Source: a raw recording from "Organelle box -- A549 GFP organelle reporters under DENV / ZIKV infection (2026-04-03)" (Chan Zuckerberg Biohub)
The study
Live A549 human lung adenocarcinoma cells, each well carrying one GFP-tagged organelle marker, were imaged in 3D on a spinning-disk confocal every 6 h, either uninfected (two replicate wells) or infected with dengue or Zika virus.

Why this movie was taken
It is one recording of a collection made to follow organelles and cell shape under the different conditions; it was not chosen for what it shows. This well received Zika virus. Left: GFP-tagged GOLGA2, a Golgi apparatus marker, as a maximum projection that may not span the whole cell depth (gamma 0.7, fixed contrast, brightest parts can saturate). Right: label-free phase of the same field, one plane. 0.352 µm per pixel. Four frames, at 0, 6, 12 and 18 h after the first; filming began a few hours after virus was added, dose not given. No channel reports which cells are infected. Cells can move, divide or detach unseen between frames. Bleaching, drift and focus are uncorrected.

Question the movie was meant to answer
Do the distribution and brightness of the Golgi marker, and the appearance of the cells, change over 18 h in a Zika-exposed well, and how does this compare with uninfected and dengue wells?

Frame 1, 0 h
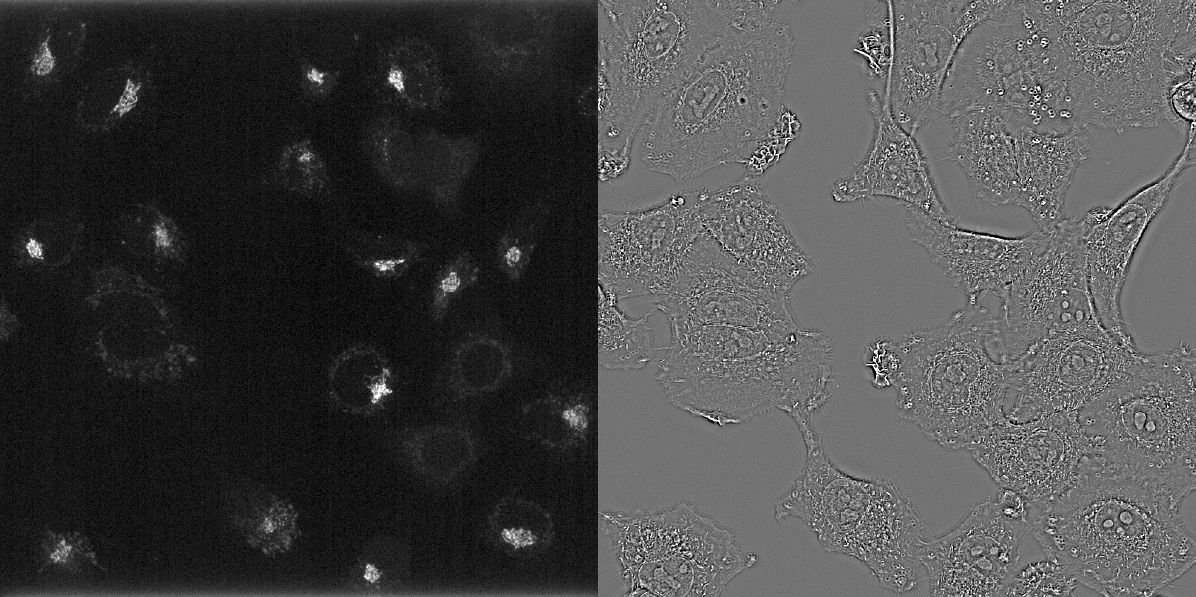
These are A549 lung epithelial cells carrying GFP-tagged GOLGA2 (GM130), a matrix protein on the cis face of the Golgi that helps tether incoming vesicles and link stacks together. In interphase, dynein normally carries Golgi membranes along microtubules toward the centrosome, where they join into a ribbon beside the nucleus. Zika replicates on ER membranes and buds into the ER, and its particles then mature through the Golgi, so the virus depends on this organelle. The experiment asks whether infection disperses, redistributes or dims it.

A few hours after virus was added, most labelled cells still have a coherent Golgi: GOLGA2 forms a compact, reticular patch against one side of the nucleus. The population is already mixed, however. Some cells have looser clusters with puncta spread around them, and several show only a faint perinuclear ring or scattered specks. These could reflect low expression, a Golgi outside the projected depth, cell-cycle state or early dispersal, and one frame cannot separate them. In phase, most cells are flat and spread, with clear nuclei and nucleoli; one holds a cluster of round vesicles, and a few shrunken, granular bodies are probably dying cells or remnants. None of this identifies infected cells, so it serves as the baseline.

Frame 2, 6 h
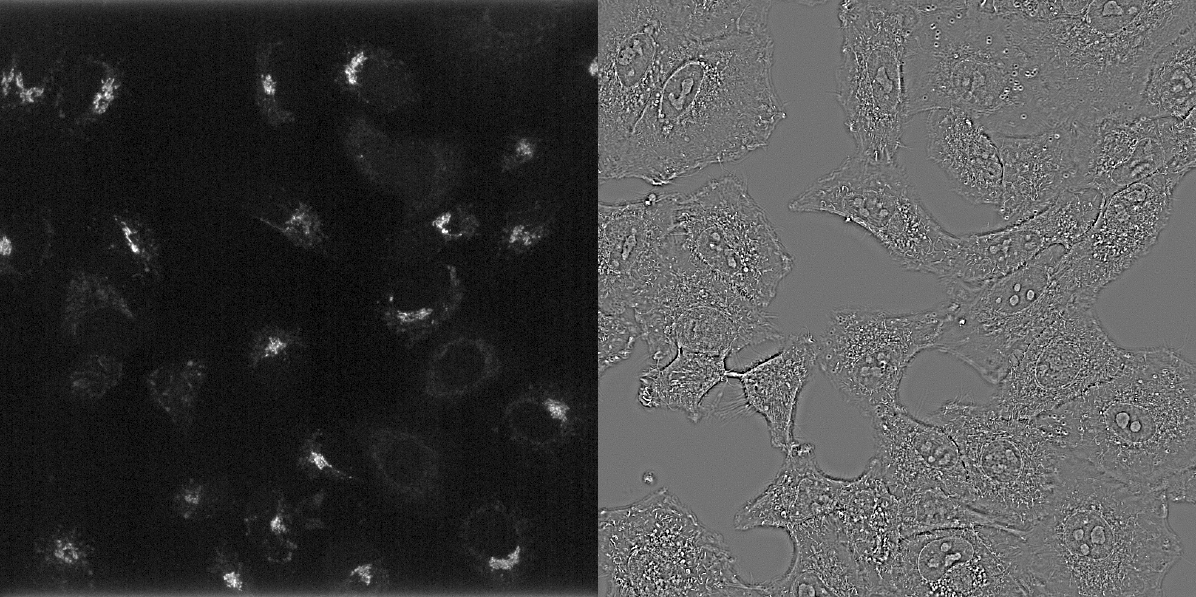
The Golgi stays largely assembled in this interval, with no field-wide dispersal: most labelled cells still hold GOLGA2 in a bright juxtanuclear patch. Some patches are stretched into bands or arcs along the nucleus, and two cells extend a thin GOLGA2-positive strand from the main patch. In one tapered cell, the strand points toward the narrow end. These are probably Golgi elements drawn out along microtubules as cells reshape and migrate, which need not involve virus.

The population is still growing and spreading, as cell-free area falls from roughly a third of the field to under a quarter. At 0 h faint GOLGA2 framed two abutting nuclei; now one of these nuclei keeps a weak crescent, and two small cells joined by a narrow bridge lie beside it. They are probably daughters of the other, although the division itself was not captured. Both carry faint, scattered GOLGA2, consistent with inherited low expression or a ribbon still reassembling after mitosis, when Golgi membranes normally disperse. Scattered signal alone is therefore weak evidence of infection. The shrunken, granular bodies seen earlier have gone from their places, probably by detaching, while most cells remain spread, with clear nucleoli and no obvious widespread cytopathic effect.

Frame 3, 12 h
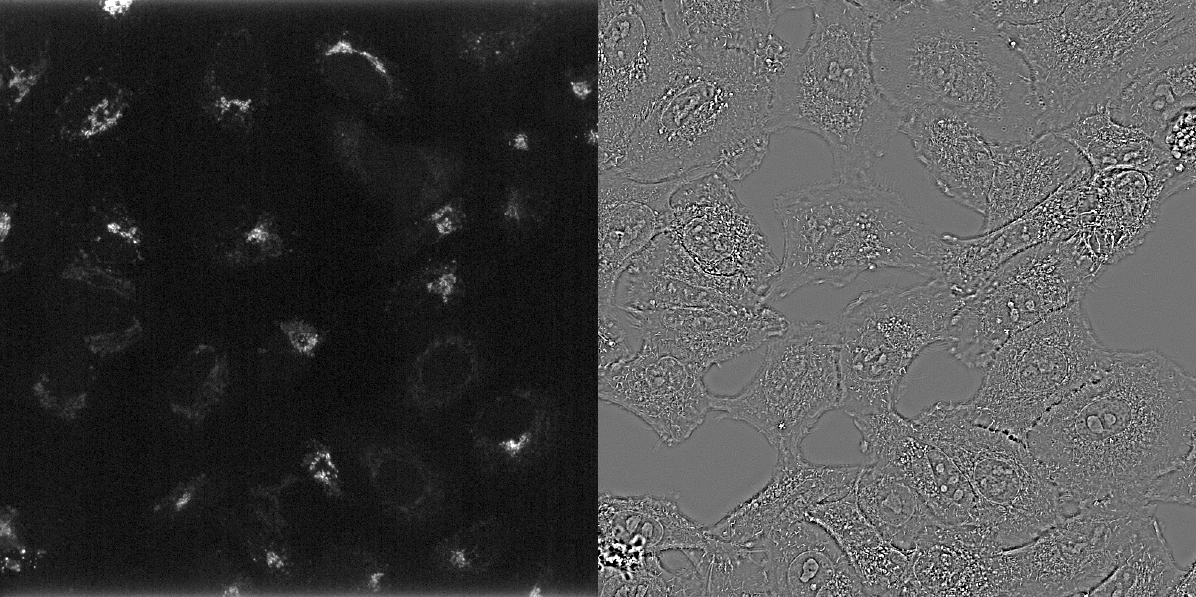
Most cells keep remodelling an assembled Golgi, but the first cells packed with coarse vesicles now appear. One is a compact body at the right edge; the other lies at the lower left. Both carry GOLGA2, as a cluster at the edge body and as separate blobs and puncta at the lower left, so Golgi break-up may already accompany injury there. Zika can cause vacuolation, but stress or death unrelated to virus could look similar. An elongated cell on the right side, probably the same one as before, has lost more than half its GOLGA2 signal since 6 h while its surface has become ridged, perhaps another early sign of stress.

Elsewhere GOLGA2 still gathers beside the nucleus. One patch has opened into a looser network with puncta around it, another that bore a strand is now an open, beaded loop, and a third has drawn out into an arc along its nucleus. The tapered cell has broadened and its strand is gone, so that extension was temporary.

The two presumed daughters have spread and their bridge is no longer visible. Their GOLGA2 is still faint but now lies in perinuclear arcs; because Golgi reassembly usually takes only an hour or two after mitosis, low inherited expression now seems the better explanation for the dimness. Nearby, two faint facing bands replace one weak crescent, perhaps after another unseen division.

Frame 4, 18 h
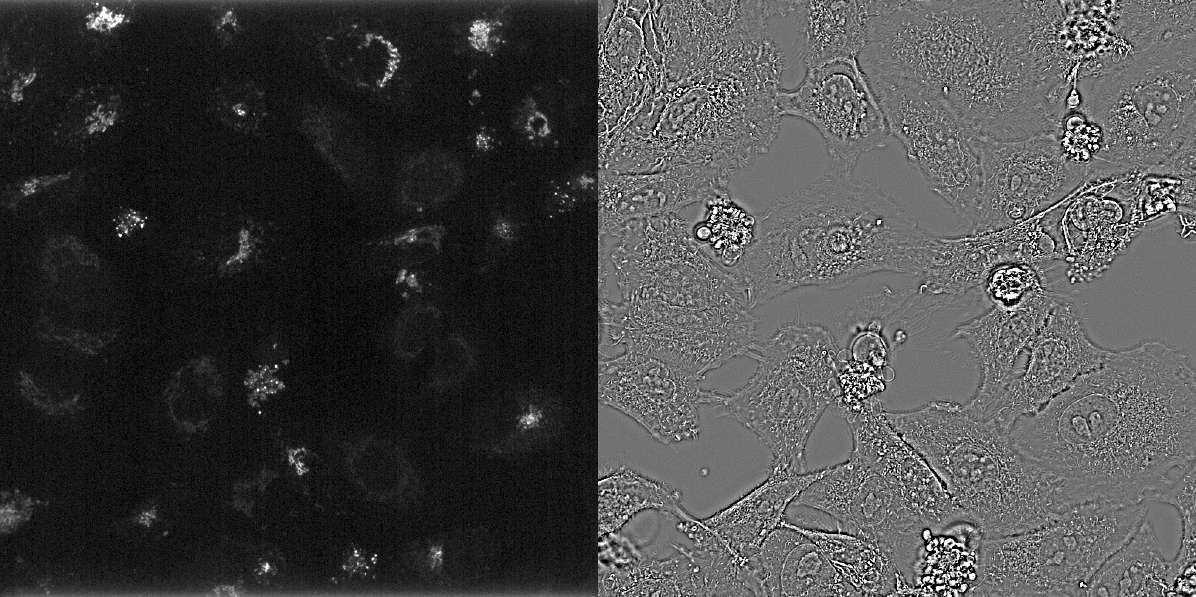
Cell death has now begun in earnest, and in the dying cells the Golgi breaks up. Seven collapsed bodies packed with vesicles or blebs lie within the field, and more are cut by its edges, against two at 12 h. All seven hold GOLGA2 as discrete puncta or blobs, unlike the unlabelled shrunken remnants of the first frame. At three or more sites, spread cells with a juxtanuclear Golgi occupied the same area at 12 h, so they probably lost ribbon and attachment within six hours. In apoptosis elsewhere, caspases cleave the tether p115, a GOLGA2 partner, and so help fragment the Golgi (PMC4495232); rounding could also crowd fragments together. Mitotic cells scatter GOLGA2 too, but in the uninfected wells they stay smooth-rimmed and are not packed with coarse vesicles.

One still-spread cell has its Golgi arc broken into beads around the nucleus with no drop in total GOLGA2, so its Golgi is rearranged, not lost, perhaps an earlier stage. Most flat cells keep a juxtanuclear patch or faint ring, and one faint ring has become two, probably by division.

Three matching uninfected fields have at most one vesicle-packed cell each at this time, whereas another field of this Zika well has several. The death is therefore probably linked to virus exposure, although nothing here shows which cells are infected. Wild-type A549 cultures survived six days after low-dose Zika elsewhere (PMC7349056), so dose and strain may matter.

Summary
A549 cells maintain their Golgi as a ribbon beside the nucleus, gathered by dynein along microtubules and linked by golgins such as GOLGA2. Zika particles made at the ER mature through this organelle.

At 0 h most labelled cells held a compact juxtanuclear patch, while others showed looser clusters or faint rings. By 6 h some patches had stretched into bands or strands, cells were filling the gaps, and two small bridged cells, probably sisters, carried weak label. By 12 h the presumed sisters had spread and ribbons had remodelled again, but two cells were packed with coarse vesicles and one right-hand cell had lost over half its GOLGA2 signal.

The main change appeared between 12 and 18 h. Seven cells, with more at the edges, were now vesicle-packed or blebbed bodies holding GOLGA2 in separate puncta or blobs, and one spread cell's Golgi arc became beaded. Most other cells stayed flat with a patch or faint ring, so the damage was patchy.

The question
GOLGA2 distribution and cell appearance both change. Patches remodel in spread cells through 12 h, then fragments appear mainly in collapsing cells; coarse, vesicle-packed texture covers about 1% of the phase field at 0 and 6 h, 4% at 12 h and 11% at 18 h. A second field of the same well reached about 10%, three uninfected fields from two wells stayed below 2%, and one dengue field reached about 3%, with a few dying or vacuolated cells. Uninfected Golgi patches stayed tight throughout, with a median spread (radius of gyration) near 2.0 to 2.3 µm. Those in this field were looser from the start, at 2.6 to 3.2 µm, and the dengue field's loosened from 2.2 to 2.7 µm or more. In BHK-21, Vero and mosquito cells, dengue and Zika likewise spread GM130 signal (PMC8648732). Brightness shows no obvious field-wide loss, but saturation, projection depth, bleaching and rounding prevent a reliable measurement. Virus exposure is thus the likely cause of the excess death, but the sample is one Zika well and one dengue field, no channel identifies infected cells, and six-hour gaps hide whether Golgi break-up precedes or follows death.

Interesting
1. The cell with a cluster of round vesicles at 0 h keeps only some of them at 6 h and seems to lose them by 12 h, while its Golgi goes from patch to arc and then to beads at 18 h at nearly constant total GOLGA2. The vesicles may be endosomal vacuoles or lipid droplets that were consumed or left the focal plane. Confidence in the cell's identity is moderate, and in any link between the two changes low. Frequent imaging with endosome, lipid and viral markers would test it.

2. The collapsed bodies mostly carry bright GOLGA2, while many faintly labelled cells remain flat at 18 h. Expression level, or a cell state tied to it, might affect infection or survival. Yet the brightest body lies where a large, weakly labelled cell with a few puncta sat at 12 h, so a faint cell may have died with its label concentrated, or a bright one moved in from the edge. Confidence is low, since numbers are small and rounding concentrates signal. Tracking cells by starting brightness, with viral staining and uninfected controls, would test it.

3. One spread cell near the right edge has GOLGA2 around a dark centre at 18 h. Its Golgi may encircle a vacuole or the centrosome. Confidence is low in one projection; 3D stacks with centrosome, lysosome and viral-envelope markers would distinguish these.

